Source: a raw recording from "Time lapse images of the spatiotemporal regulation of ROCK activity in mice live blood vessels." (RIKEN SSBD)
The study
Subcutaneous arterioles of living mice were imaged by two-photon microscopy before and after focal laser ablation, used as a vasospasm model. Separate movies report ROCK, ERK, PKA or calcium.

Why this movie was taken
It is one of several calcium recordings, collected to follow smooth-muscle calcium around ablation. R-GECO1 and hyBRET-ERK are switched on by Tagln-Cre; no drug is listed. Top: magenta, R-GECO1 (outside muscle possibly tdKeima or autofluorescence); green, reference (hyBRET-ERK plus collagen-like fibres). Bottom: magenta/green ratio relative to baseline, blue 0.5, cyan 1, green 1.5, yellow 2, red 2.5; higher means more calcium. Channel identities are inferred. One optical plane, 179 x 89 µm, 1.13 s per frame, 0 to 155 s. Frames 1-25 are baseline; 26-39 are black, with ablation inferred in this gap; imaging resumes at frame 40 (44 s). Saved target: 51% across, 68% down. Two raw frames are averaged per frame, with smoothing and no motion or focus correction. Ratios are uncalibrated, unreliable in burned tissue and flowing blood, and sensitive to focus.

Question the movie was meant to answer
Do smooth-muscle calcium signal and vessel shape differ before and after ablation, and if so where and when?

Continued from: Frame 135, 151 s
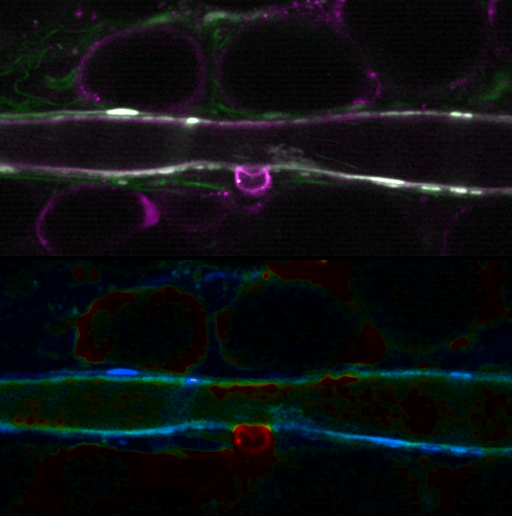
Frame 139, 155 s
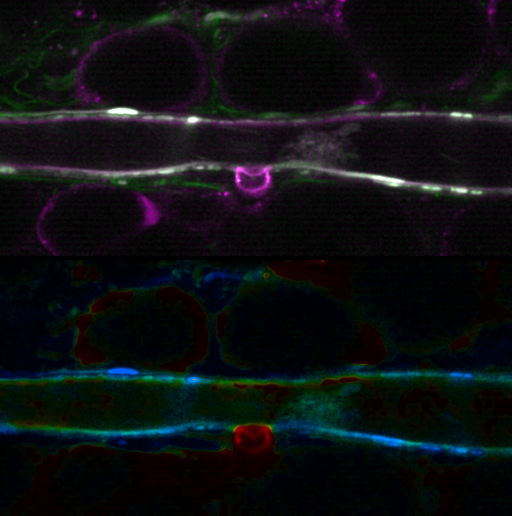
The wounded arteriole probably rebuilds its platelet thrombus once more as the recording ends. The tuft on the lining beside the wound grows from about 13 to 28 µm long in four seconds, rising across the lumen by 154 s and sending a lobe along the opposite wall by 155 s. In that last step its wound-facing edge shifts at least 5 µm away from the injury, as if flow were stretching or loosening it. This third cycle supports an adhesive lining that keeps recapturing platelets. The aggregate carries signal in both channels, perhaps because Tagln-Cre, reported to act in platelets and shown in other blood cells (PMC9263136), labels some of them, so its ratio near 1 is not a dependable calcium reading.

The vessel 30-50 µm beyond the wound narrows by about 1 µm as the mass rises, while the vessel upstream does not, a weak repeat of the earlier dips. R-GECO1 shows no surge, staying mildly raised opposite the wound.

Away from the wound both flanks are now about 2 µm wider than before injury, near 22 and 26 µm, while the wounded segment remains 2-3 µm narrower. Low tone after a spell of blocked flow could allow this, although the plane is not exactly the baseline one. The sphere persists, without visible repair.

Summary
Hoop-like smooth muscle sets this arteriole's calibre, balancing contraction against blood pressure. From 0 to 27 s its tone was steady, without a calcium surge. After the unseen ablation, at 44 s, muscle on both walls had thickened and narrowed the vessel to a slit, with R-GECO1 raised along it and most near the wound. Calcium-driven contraction probably spread between coupled cells, though pressure loss may have contributed. Constriction peaked near 46 s; one flank then eased to about 14 µm by 56 s as calcium fell, and the other stayed shut. From 64-65 s that shut, upstream flank was inflated to near resting calibre within about ten seconds while blood crept toward the closed pinch at about 3 µm per second. The downstream flank followed from about 73 s, widening fastest as streaming blood reappeared at 81 s, and the wound itself opened gradually. From 109 s granular masses, probably platelets, grew just beyond the wound; one was swept downstream at 134 s and another by 144 s. When a mass first spanned the lumen, at 115-120 s and 139-140 s, the downstream vessel narrowed for seconds while the upstream vessel did not. At 155 s both flanks are about 2 µm wider than before injury, the wound is 2-3 µm narrower, and a third mass is growing.

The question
Largely answered for shape, partly for calcium. Shape clearly differs: baseline frames (0-27 s) show an open vessel, 44-64 s a long constriction, 65-76 s upstream reopening, 73-101 s downstream reopening, and 155 s flanks slightly dilated with residual narrowing at the wound. Calcium probably differs too: at 44 s muscle near the wound reads about 1.2-1.5 against 0.75-1 before, and distant muscle 20-30% above its own resting value. It returns to rest in about five seconds far away and ten to fifteen near the wound, before most of the reopening, which therefore tracks returning pressure more than falling calcium. Later elevation opposite the wound (about 1.5 against 1.15 before) is less secure, because that wall is dim and borders a high-ratio strip. Three sister recordings also resume with a narrowed vessel and a raised ratio. Onset, peak and spread were lost in the 17-second gap, and focus shifts altered which cells were sampled. Without a sham control, cause is not established.

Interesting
1. Granular masses grow and are shed repeatedly beside the wound (109-155 s), one caught streaming away at 134 s. This suggests platelets sticking to injured lining. Confident of cycling and shedding, less of identity. Test: label platelets with anti-GPIb, block their adhesion, and track flow.

2. The downstream vessel narrows without an R-GECO1 surge when a mass spans the lumen (115-120 and 139-140 s), while the upstream vessel keeps its calibre. Lost pressure beyond a leaky plug is the likeliest cause; platelet mediators or calcium sensitization remain possible, since the waist at the mass is deepest and some spanning masses cause no narrowing. Moderately confident. Test: measure pressure or flow on both sides, deplete platelets, inhibit ROCK, and image in volumes.

3. The two flanks reopen in order, upstream at 65-76 s and downstream at 73-101 s, on either side of a pinch that opens later. This suggests the wound acted as a valve, and that flank recovery reports returning pressure as well as muscle relaxation. Fairly confident of the order. Test: block or restore flow elsewhere without ablation.

4. At 155 s the wall opposite the wound is nearly back in place, but the wounded wall still bows inward by about 2-3 µm beside the persistent sphere. Local damage or stiff burned matrix, rather than active tone, could hold it. Moderately confident. Test: apply a vasodilator, follow for hours, and image collagen and membrane integrity.

